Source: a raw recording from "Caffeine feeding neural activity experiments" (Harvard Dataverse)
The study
Five starved, tethered adult female Drosophila were imaged in 4-min trials before, during and after drinking sucrose alone (one fly) or sucrose with 8 mg/ml (one fly) or 40 mg/ml caffeine (three flies). Pre-feeding trials and the sucrose fly are controls; trials of one fly are repeated measures.

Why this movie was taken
It is one post-feeding trial of the low-caffeine fly (starved 21-23 h) on an air-supported ball, starting 24.6 min after the start of its feeding trial (8 mg/ml caffeine + 8 mg/ml sucrose). Nothing is fed here. Top left: two-photon cross-section of the cervical connective, axons appearing as ellipses, dorsal up (inferred), paired giant fibres at the dorsal midline; pan-neuronal GCaMP6f green (calcium), tdTomato magenta (anatomy), not motion-corrected. Top right: motion-corrected GCaMP dF/F, black 0 or less, blue 40%, red 100%, orange 200%, yellow 300%, white 400% or more; F0 from this trial's dim frames; residual motion can mimic signal, mainly at edges. Bottom: synchronised side camera, head right, averaged, so moving legs or ball blur. 243 frames, 0.986 s each (16 scans averaged), 0-239.5 s; 0.48 µm/px across, about 0.5 vertically (inferred).

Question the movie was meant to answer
Does calcium activity in the connective's axons change during this post-feeding trial, where and when, and how does any change relate to the fly's visible behaviour?

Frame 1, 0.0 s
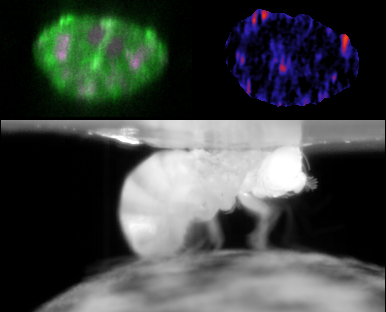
The cervical connective is the fly's neck cable. Descending axons carry brain commands through it to the leg, wing and abdominal circuits of the ventral nerve cord, while ascending axons return information about the body's state and movement. Spikes open voltage-gated calcium channels, and GCaMP6f reports the resulting calcium, slowly enough that each one-second frame sums many spikes. Caffeine could alter this traffic by blocking adenosine receptors, by raising cAMP or by releasing stored calcium, though its main targets in flies are debated (PMC4751479). This trial asks what the axons do about 25 minutes after feeding began; alone it cannot separate caffeine from sugar, satiety or elapsed time.

The connective starts with weak, scattered dF/F, about 10-15% across its interior, so its axons are not silent. The two giant fibres stand out at the dorsal midline as large, GCaMP-poor profiles, and stronger dF/F is confined to small patches, one near the centre at about 80% and others dorsally and laterally along the rim, where residual motion could contribute. The fly stands on the ball with a large, rounded abdomen curled down to its surface, perhaps distended by food or eggs. Its forelegs and parts of the ball are smeared, so some leg movement is likely, but one averaged frame cannot distinguish walking from adjustment or grooming.

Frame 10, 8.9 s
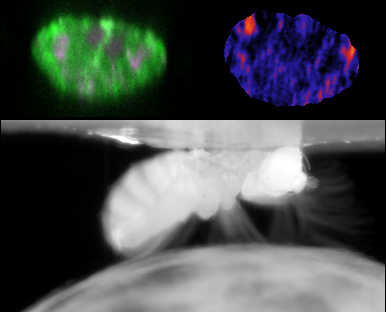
The fly, already moving its legs and the ball, changes from a crouched posture to an extended one, and axonal calcium rises with it. At 1-5 s blurred hind legs reach out behind the curled abdomen; from about 6 s the forelegs sweep widely ahead of the head, and by 8 s the abdomen is uncurling backward. Abdominal extension probably reflects a changed balance between its dorsal and ventral muscles, driven by abdominal motor neurons. The smeared ball and legs suggest stepping or pushing, though the forelegs may be reaching or waving. The rounded abdomen noted at the start was therefore partly posture, not just distension.

The central calcium patch fades within 2 s and returns only weakly around 6 s. Average dF/F across the interior roughly doubles, to about 25% by 8.9 s. The dorsolateral and lateral rim patches flicker and then exceed or approach 100%, a weaker dorsal midline signal builds, and from 7 s a ventrolateral group appears on one side. The timing fits axons recruited with the movement, as descending drive or ascending feedback, but the same posture change could shift tissue at this edge. The giant-fibre profiles remain dim.

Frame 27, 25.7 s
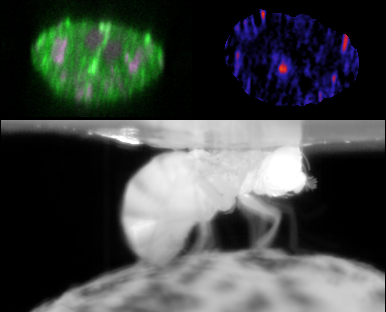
The fly keeps its legs working, breaks off for one brief rest, then curls, and central and rim axons follow different courses. While the abdomen is extended at 9-14 s and 18-20 s, the dorsolateral, lateral and dorsal midline rim is strongest. A compact patch just ventral to the giant fibres lights up with the partial curl at 14.8-15.8 s and with the full curl at 25.7 s. It is also clear at 16.8 and 24.7 s with the abdomen extended but moving, and absent at 23.8 s with it partly curled, so it does not simply mark a curled posture. GCaMP brightens there while tdTomato at the same spot hardly changes, favouring real calcium, as descending drive or ascending feedback.

At 20.8-21.8 s the ball is sharp and the legs are planted, with the proboscis extended by 21.8 s. Interior calcium falls, yet the dorsolateral patch reaches its brightest so far, about 150% across the patch, and the lateral rim stays bright. Rim signal therefore does not require movement; it may be continued firing, but the section has slid about 1-2 µm sideways, so displaced tissue could exaggerate it. The giant fibres stay dim.

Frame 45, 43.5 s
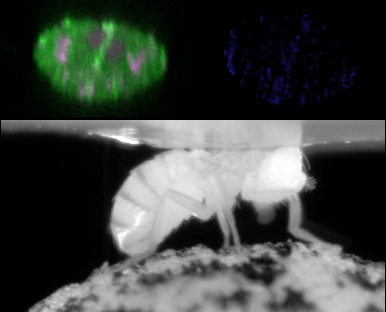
The fly pauses twice, and axonal calcium falls across the whole connective only in the second pause. At 29.7-30.7 s the ball is nearly sharp and most legs are planted while the forelegs sweep; the interior quiets, but dorsolateral and lateral rim patches strengthen, the former to about 150%. By 43.5 s the fly is at rest with legs planted, proboscis extended and abdomen partly uncurled, and dF/F is near baseline everywhere, including the rim. This fits reduced descending drive and less ascending feedback from moving legs, although less tissue motion could also quiet the edges.

The central patch is lost in the stretch at 28.7-30.7 s and stays near 100% through a moving curl at 31.7-36.6 s. It then fades by 38.6 s, as the proboscis extends, although the abdomen is curled and the legs and ball still blur. It returns at 41.6 s and is still about 80% at 42.6 s, when the ball has nearly stopped but the legs have not, and is gone one frame later. Its axons thus follow neither static curl nor ball rotation; they may carry drive or feedback for particular leg and trunk movements. The giant fibres remain dim.

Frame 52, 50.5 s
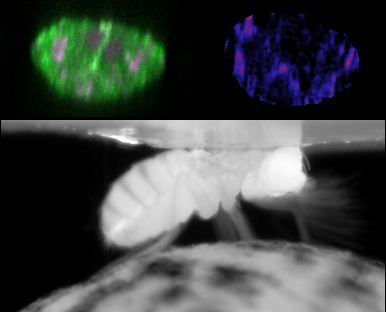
Axonal calcium now switches with whole-body movement: two bouts of vigorous leg and ball motion each raise it, with a quiet pause between. Legs and ball blur at 44.5 s while dF/F is still low, and dorsal and lateral rim patches brighten at 45.5 s, joined by a central patch at 46.5 s. By 47.5 s the legs are planted and dF/F is falling, reaching near baseline at 48.5 s. Movement resumes at 49.5 s and calcium rises at 50.5 s. These one-frame delays, close to the time resolution, cannot separate command from feedback. Rims on both sides brighten together, which a simple sideways shift would not readily produce, though deformation could.

A foreleg keeps sweeping during the pause, so that alone does not sustain the signal. The bulge recurs below the head at 49.5 s, supporting proboscis extension, while the connective is still quiet. Proboscis motor neurons lie in the brain's subesophageal zone and leave through the labial and pharyngeal nerves, bypassing the neck (PMC5315463).

The central patch appears in both bouts with the abdomen extended, so curling is not required. The giant fibres stay dim.

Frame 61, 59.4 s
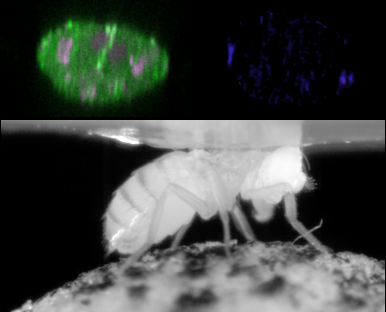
Axonal calcium again follows whole-body movement, in two bouts of different length. While the legs and ball blur at 50.5-53.4 s, both lateral rims strengthen. The fly then plants most of its legs and the ball slows by 55.4 s, with dF/F near baseline. One brief burst at 56.4 s raises it across much of the section within that same frame, and it falls by 57.4 s as the legs are replanted. The lag at 50.5 s is therefore not consistent, and the quick fall fits axons ceasing to fire together, though motion may add to it.

By 59.4 s the fly stands still with its proboscis clearly extended, confirming the earlier bulge. Small patches remain on one lateral edge and, opposite, ventrolaterally. They may be axons active at rest or during extension, but they grow as the section settles about 1.6 µm sideways from its average place, and are only faint at 55.4 s when the proboscis is out and the shift is smaller. Tissue position is therefore a strong alternative.

The central patch weakens at 51.5 s and recovers at 52.5-53.4 s during continuous movement, so it does not simply report motion. The giant fibres stay dim.

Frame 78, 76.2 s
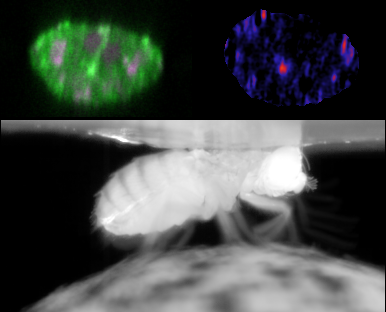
The fly rests until 61.4 s, makes short bouts, then stands for several seconds before a vigorous one, and calcium mostly follows. Through 60.4-61.4 s, motionless with the proboscis out, it keeps the same lateral and ventrolateral edge patches, which weaken as the section shifts back with movement at 62.3-63.3 s. dF/F spreads at 63.3 and 67.3 s, while legs and ball blur, and is near baseline at 65.3 and 68-71 s, when the middle and hind legs are planted and only the forelegs sweep.

From 72 to 75 s the ball and hind legs are still steady, yet lateral and ventral patches brighten. The forelegs reach higher and wider then, so this could be foreleg drive or feedback or a command building before the next bout. One lateral edge drops out of the signal map meanwhile, however, pointing to displaced tissue.

By 76.2 s the fly moves vigorously and lifts its abdomen, and the central patch jumps from about 30% to 105%. Raw GCaMP brightens there while tdTomato hardly changes, favouring real calcium. Its weaker appearances at 62-63 and 67.3 s also coincide with a blurred abdomen, so these axons may relate to trunk adjustment rather than curling. The giant fibres stay dim.

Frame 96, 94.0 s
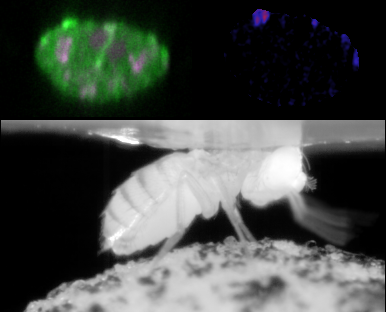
The fly rests, moves through a longer active phase broken by one brief pause, then rests again. At 79.2 s dF/F is near baseline with the proboscis out and a foreleg still moving; by 80.2-81.2 s even the forelegs are planted, and the lateral and ventrolateral edge patches of 59-61 s return. The section again slides about 1.5 µm sideways over those frames, so the patches may mark complete rest or simply this resting tissue position.

Movement begins at 82.1 s, and the central patch reaches about 90% at 83.1 s with the abdomen lifted. It weakens by 85.1 s while weak dF/F spreads and dorsolateral and lateral rim groups build to about 100% by 87.1 s, fitting brief central firing around onset and slower accumulation at the rim. At 89.1 s the fly slows, plants most legs and extends its proboscis; the central patch fades but the rim groups persist. Movement at 90-92 s brings the central patch back, again with the abdomen raised.

By 94.0 s the middle and hind legs are planted and the interior is quiet, but the dorsolateral patch persists. It may be continued firing or activity tied to the still-sweeping forelegs, though the rim bulges there, so local deformation could contribute. The giant fibres stay dim.

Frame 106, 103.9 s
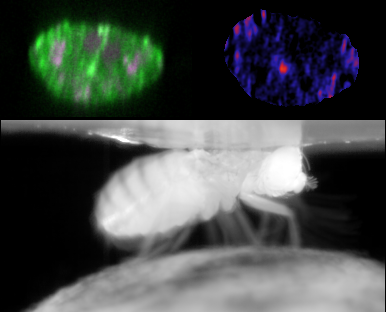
Axonal calcium rises in two short bouts of whole-body movement and returns near baseline in the pause between them. At 99.0 s and again at 103.9 s the legs and ball blur, and much the same set lights up: the central patch, dorsolateral axons on one side and lateral to ventrolateral axons on the other. This repeatability suggests the same pathways are recruited each time, as descending drive or ascending feedback, though the connective also shifts similarly in both bouts and its streaked signal points to some distortion.

At 97.0 s a leg is already stepping and the ball smears slightly while the proboscis is extended, yet dF/F stays low, so small movements recruit little detectable calcium. The dorsolateral patch lasts to 97.0 s but is nearly gone by 100.9 s despite sweeping forelegs, arguing against foreleg movement alone sustaining it. Several seconds is long for GCaMP6f clearance, favouring continued firing or deformation.

The central patch accompanies abdominal movement in both bouts, most clearly the lift at 103.9 s. The giant fibres stay dim.

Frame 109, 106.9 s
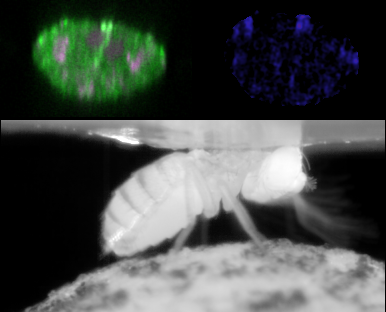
The fly settles out of its movement bout and axonal calcium drains away in stages, with a dorsal midline group following a different course. At 104.9 s the abdomen has lowered and the ball is slowing; by 105.9 s the visible middle and hind legs are planted and the ball is sharp. The central patch is lost within one frame, while weak dF/F is still widespread. This fits a brief burst tied to the lift, though the axon could also have shifted out of plane. Its absence as the abdomen lowers weakens my idea that it reports adjustment in either direction.

As movement ends, a dorsal midline patch above the giant fibres appears and persists weakly to 106.9 s, alongside fading dorsolateral and lateral patches. Raw GCaMP shows a bright pair of profiles there, so these axons may fire at stopping or with the still-sweeping forelegs. However, distortion during the bout may have hidden earlier signal. By 106.9 s the interior is near baseline; the giant fibres stay dim.

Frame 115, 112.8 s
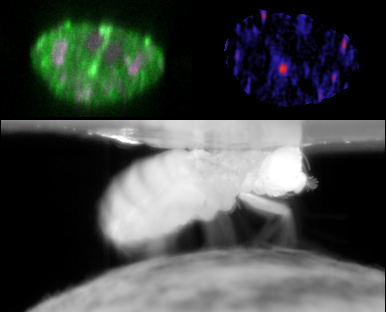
The fly rests for about four seconds, then launches into a new bout, and axonal calcium switches from its quietest state to widespread activity within one frame. From 106.9 to 110.8 s the middle and hind legs stay mostly planted and dF/F drains away. The dorsal midline patch is gone by 109.9 s although the forelegs still sweep, so sweeping alone does not sustain it. The proboscis extends at 109.9-110.8 s while the connective is near baseline, and is withdrawn as movement starts.

At 111.8 s the legs and ball blur and the central patch appears, with no visible lead; by 112.8 s it reaches about 100% or more, as the abdomen blurs and rises slightly. Raw GCaMP brightens there while the giant-fibre outlines remain clear, favouring real calcium, perhaps a descending drive for onset and trunk adjustment, or feedback from it. Small rim patches join it. A weak dorsal midline signal also returns, so my link to stopping now looks doubtful. The giant fibres stay dim.

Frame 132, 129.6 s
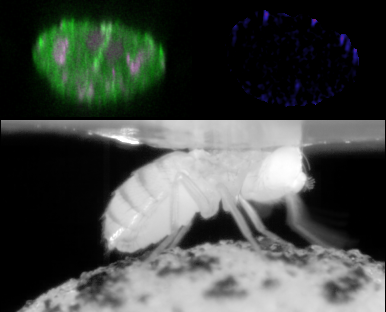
The fly runs through several short bouts separated by brief stands, and central and rim axons take turns within them. At 114.8-115.8 s most legs are planted, the proboscis comes out and dF/F falls to near baseline, except for a weak dorsal midline patch, which outlasts the bout as it did at 105.9 s; it may reflect slow calcium clearance or firing around stopping. At 116.8-117.8 s the fly moves again and curls, and the central patch returns at about 100%, fading by 118.8 s as it uncurls and slows.

At 120.7 s the forelegs sweep high and wide but little calcium rises, again showing that sweeping alone recruits few detectable axons. Legs, ball and abdomen move from 121.7 s; the central patch is faint then, about 100% at 122.7 s, and indistinct by 123.7 s as dorsolateral and lateral rim axons brighten and stay bright to 124.7 s. A single-frame bout at 126.7 s, with the abdomen swinging, brings the central patch back. The order suggests brief central firing early in a bout and slower rim build-up, as drive or feedback.

By 129.6 s the fly has stopped and the interior is quiet. The remaining rim patches could be residual calcium or distortion. The giant fibres stay dim.

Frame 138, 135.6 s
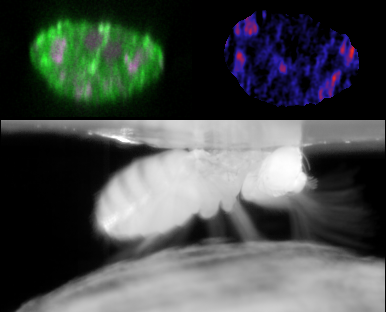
The fly sits through another near-complete rest, then bursts into movement, and central and rim axons follow different time courses. From 130.6 to 132.6 s even the visible foreleg is planted and the proboscis is extended, while most of the connective falls silent. Small patches nevertheless settle on one lateral edge and, opposite, ventrolaterally, persisting to 133.6 s. This repeats the rests at 59-61 and 80-81 s, also motionless with the proboscis out. In other recordings, some ascending neurons encode rest and others proboscis extension (PMC10076225). But each time the section has also slid about 1.5-2 µm in the same direction, so a resting tissue position could produce the same edge pattern and cannot be separated here.

At 133.6 s a faint foreleg sweep begins without added calcium. By 134.6 s the legs and ball blur, the abdomen lifts, and the central patch peaks. It weakens at 135.6 s as both lateral rims and a dorsolateral group strengthen, suggesting brief firing around onset or lift, followed by accumulating activity elsewhere. The giant fibres stay dim.

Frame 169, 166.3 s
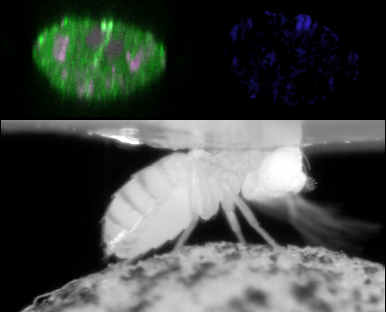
The fly alternates stands of several seconds with short bouts, and axonal calcium keeps switching with them. A bout at 139.5-140.5 s strengthens the dorsolateral group most. In the stand at 142.5-146.5 s the middle and hind legs are planted and the interior is silent, but one small dorsolateral patch holds near 40%, too long for simple clearance, so either continued firing or the bulging rim. Movement at 147.5-149.4 s raises rim signal with little central; at 150.4-152.4 s, with the abdomen swinging, the central patch reaches about 95%, and it returns at 155.4 s.

From 156.4 to 161.3 s the fly stands and dF/F falls almost to nothing despite sweeping forelegs, apart from scattered spots at 160.3 s. At 162.3-163.3 s a short bout swings and lifts the abdomen and the central patch rises to about 80%; at 164.3 s it fades as the fly slows and the dorsolateral and lateral rims peak.

The dorsal midline pair rises late in this bout and stays weakly bright to 166.3 s while the rest of the connective empties, again as a bout ends. This fits firing around stopping or slow clearance; sharp outlines there make distortion less likely. The giant fibres stay dim.

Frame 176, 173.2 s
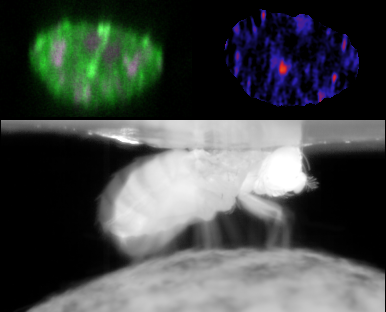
The fly moves from small leg adjustments through a one-second movement into a vigorous bout, and its central axons switch on with each larger movement, while the dorsal midline group spans all of it. At 167.3-168.2 s the legs reposition and the ball moves a little, yet the interior stays near baseline, so modest stepping recruits few detectable axons. At 169.2 s the legs blur and the abdomen curls, and the central patch rises to about 70%, fading by 170.2 s as the abdomen extends again.

At 171.2 s the legs and ball blur, the abdomen lifts and the forelegs bend toward the ball; within that frame the central patch reaches about 100%, with smaller patches along the rim. It persists as the abdomen lowers at 172.2 s and swings at 173.2 s, so its axons need not fire only briefly at onset or lift. GCaMP brightens there without a matching tdTomato change, supporting real calcium, although the section also shifts. These axons more likely carry drive or feedback for vigorous leg movement with trunk movement.

The dorsal midline signal continues through the adjustments and strengthens somewhat in the bout, so my stopping idea is again doubtful. The giant fibres stay dim.

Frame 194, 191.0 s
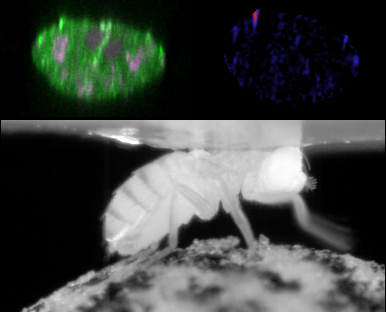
The fly alternates between a curled and a stretched abdomen while its legs work, with two brief stops, and two axon groups divide broadly along those postures. The central patch is near or above 100% through the curl at 174-177 s. At 179.1 s the abdomen is stretched and the ball is moving fast, yet the patch is gone, replaced by dorsolateral and lateral rim groups with weak, widespread dF/F. At 181.1 s the fly stops with its proboscis out and most dF/F falls. Curling again at 182.1 s it brings the patch back, to about 120% by 184.1 s, and it stays strong at 185.1 s although the ball has slowed. My link to vigorous stepping was therefore too simple: these axons probably carry drive or feedback for leg movement with abdominal curling.

At 188.0 s the abdomen has uncurled, the ball is nearly still and the patch is gone. One short curl at 189.0 s restores it to about 100%, and by 191.0 s the fly stands with only a foreleg sweeping. Much the same rim spots recur in each curl, so posture also moves the tissue. One dorsolateral patch remains, bright in raw GCaMP, but it sits on a bulging rim. The dorsal midline signal fades too, and the giant fibres stay dim.

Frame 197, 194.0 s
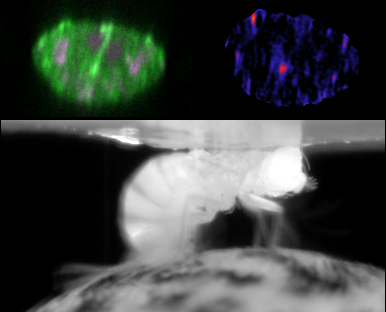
The fly goes from standing into a bout of leg movement with a deepening abdominal curl, and the central axons come on with it, as my curling link predicted. At 192.0 s the abdomen is still extended and dF/F is at its quietest, though faint ghosting shows legs starting to shift and the proboscis probably extending briefly. By 193.0 s the ball and hind legs blur, the abdomen has curled under and the central patch appears; at 194.0 s the curl is tighter, the forelegs bend down to the ball and the patch is larger.

The calcium shows no visible lead, so descending drive and ascending feedback remain possible. Raw GCaMP brightens at the ventral end of the oblique strip between the clearly outlined giant fibres, favouring real calcium, although curling could still bring that axon into the plane. Weak dF/F spreads more slowly, and lateral rim patches join by 194.0 s. The dorsolateral patch dips at 192.0 s and returns with movement, so it is not simply residual calcium. The giant fibres stay dim.

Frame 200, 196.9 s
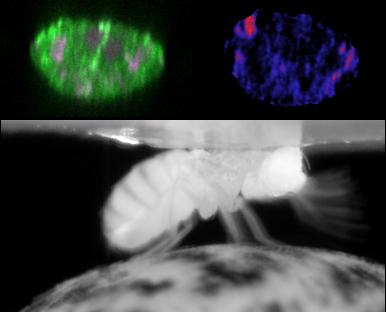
The fly ends its curled bout and uncurls, and axonal activity passes from the central patch to the rim, the same division seen at 179.1 s. The abdomen stays curled to 196.0 s, yet the central patch dips at 195.0 s, when the ball is most smeared, and recovers at 196.0 s. These axons therefore report neither stepping speed nor a held curl alone. The dorsolateral patch dips and returns with it, and the spots across the section at 194.0 and 196.0 s match closely. That could mean the same axons fired again, or that the tissue returned to the same position; at the central patch, GCaMP rises far more than tdTomato at the same spot, which favours calcium, while the rim is less secure.

By 196.9 s the abdomen is extended, the middle and hind legs are nearly settled and the forelegs sweep widely. The central patch has faded, while dorsolateral and lateral axons strengthen and weak dF/F spreads. This may combine calcium accumulated during the bout with drive or feedback for uncurling, though the tissue also shifts. The giant fibres stay dim.

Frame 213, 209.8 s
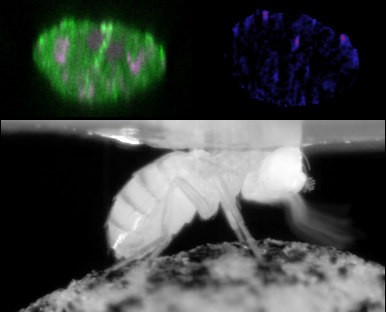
The fly stops, runs through one more curling bout and stops again, and the central axons come on with movement and go off with it. At 197.9 s the legs are planted and the ball is sharp, but rim signal is still strong and two ventral patches brighten for that one frame, probably residual calcium in displaced tissue. By 198.9 s dF/F is near baseline almost everywhere, fitting fast calcium decay, though tissue settling could contribute. At 199.9 s the proboscis is out and faint lateral and ventrolateral edge patches return with a sideways slide, as in earlier rests.

By 200.9 s the legs and ball blur and the central patch is already about 80% while the abdomen is still extended, so curling is not required. It then fluctuates between about 85 and 120% as the abdomen curls, partly reverses at 203.9 s and curls again at 204.9-205.9 s, so full curls are strongest but only slightly. By 207.8 s the fly has stopped partly curled and the patch is gone, so static posture does not sustain it.

Rim and weak dorsal midline signals briefly outlast movement, then fade by 209.8 s. A tiny new patch between the giant fibres may be an axon firing at rest or a slight displacement of their borders. The giant fibres stay dim.

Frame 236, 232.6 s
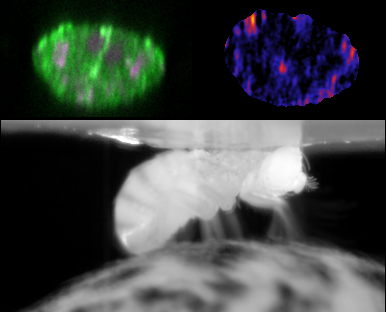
The fly alternates between standing and vigorous movement, and the connective still switches between near silence and the familiar active pattern late in the trial. Brief movement at 210.8-211.8 s brightens dorsolateral and lateral rims without the central patch. During the stands at 212.8-216.7 and 224.7-228.6 s the middle and hind legs are planted and the interior is near silent although a foreleg mostly keeps sweeping. Dorsolateral and lateral patches fade by 214.8 s in the first; in the second the dorsolateral one persists to the end. The tiny patch between the giant fibres is gone by 213.8 s, so it was not a steady rest signal.

At 217.7 s the legs and ball blur and the abdomen starts under while the central patch is only faint; one frame later it reaches about 100%, so calcium was probably still building. By 221.7 s the central, lateral and ventrolateral axons are all bright. The next bout starts at 229.6 s: the central patch is strong at 230.6 s with the abdomen extended, halves at 231.6 s when the ball moves fastest, and returns in the curl at 232.6 s with stronger dorsolateral signal. This supports repeatable recruitment as descending drive or ascending feedback, although a repeated tissue shift could contribute. The giant fibres stay dim.

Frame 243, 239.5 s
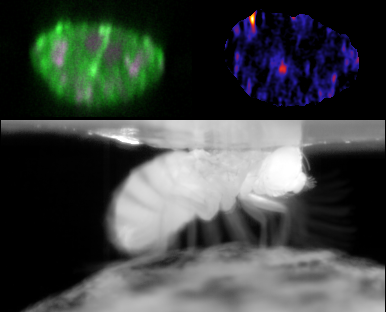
The fly stays in a curled, leg-moving state to the end of the trial, and its central axons stay active with it. The legs keep stepping or adjusting while the abdomen remains curled to 237.5 s, and from 233.6 s faint streaks behind the abdomen suggest hind legs swinging backward. The central patch is present throughout, about 70% and partly split at 233.6-235.5 s, then compact and about 100% from 236.5 s, with a small dip at 238.5 s. It remains strong at 239.5 s as the abdomen partly uncurls and the ball slows, again suggesting drive or feedback for leg movement with trunk adjustment rather than ball speed or curl depth. Lateral and ventrolateral rim axons weaken after 232.6 s despite continued movement, so the groups are separable. The dorsolateral patch dips and then intensifies to about 130%, but on a narrow bulging edge where displacement could exaggerate it. The giant fibres stay dim.

Across the trial, axonal calcium changed repeatedly with behaviour, mainly centrally and along the rim, without visible giant-fibre recruitment. Whether caffeine shaped this needs the control trials.

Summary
The cervical connective carries descending commands from the brain to the nerve cord's motor circuits and returns ascending information about the body. GCaMP6f reports spike-driven calcium in its axons, but does not show which way the signals travel.

The fly moved almost continuously for the first 42 s, with short pauses near 21 and 30 s, then alternated rests and bouts to the end, and axonal calcium switched with it. In rests (43.5, 68-71, 109.9-110.8, 156-161, 214.8-216.7 s), most of the connective fell near baseline. In bouts, weak dF/F spread and small groups strengthened: an axon patch ventral to the giant fibres, and dorsolateral, lateral and ventrolateral rim axons. The central patch averaged about 65% during movement and 10% at rest, and usually came on in the first frame of a bout. Rim groups often peaked later or alone (123.7-124.7, 164.3, 179.1, 196.9 s). The giant-fibre profiles varied only about 4% in raw GCaMP.

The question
The movie answers this largely. Calcium changed repeatedly, centrally and along the rim, rising with leg, ball and abdominal movement (correlation of mean dF/F with ball blur about 0.74) and falling within a few seconds of stopping. Clear contrasts are 110.8 versus 111.8-112.8 s, 161.3 versus 162.3-163.3 s, and 204.9-205.9 versus 207.8-209.8 s. The central signal is the best supported: GCaMP there doubled while tdTomato at the same spot rose at most about 10%. Rim GCaMP rose about 1.7-fold with a tdTomato rise near 15%, so motion adds to it, especially in the bulging dorsolateral patch. One-second frames show no calcium lead over movement, so command and feedback cannot be separated. The same fly's unfed trial shows the same central and rim groups switching with movement, so the pattern does not need caffeine. The fly moved in roughly 63% of frames here against 26% unfed, but the sugar-only fly moved in about 72%, and single trials cannot attribute the difference to caffeine.

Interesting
Within bouts, the central axons followed neither ball speed nor a held curl (38.6-39.6, 179.1, 195.0, 207.8 s), and were strong at 42.6 s with the ball nearly still. They may carry drive or feedback for leg movement combined with trunk adjustment. I am fairly sure that this is calcium, and unsure of its direction. Faster volumetric imaging and split-GAL4 lines for candidate neurons with silencing could test it.

Forelegs often swept widely with little added calcium (120.7, 156.4-161.3, 224.7-228.6 s). Local nerve-cord circuits may sustain sweeping with few detectable descending axons. I am fairly sure of the dissociation and unsure of the cause. Leg tracking and imaging after cutting the connective could test it.

In repeated rests with the proboscis out (21.8, 59.4-61.4, 80.2-81.2, 131.6-133.6, 199.9 s), lateral and ventrolateral edge patches appeared. Some ascending neurons do encode rest or proboscis extension (PMC10076225), but the section slid about 1.5-2 µm the same way each time, so a resting tissue position is at least as likely; confidence in neural activity is low. Imaging ascending-neuron drivers while tracking proboscis and legs, with red-channel correction, could separate these.

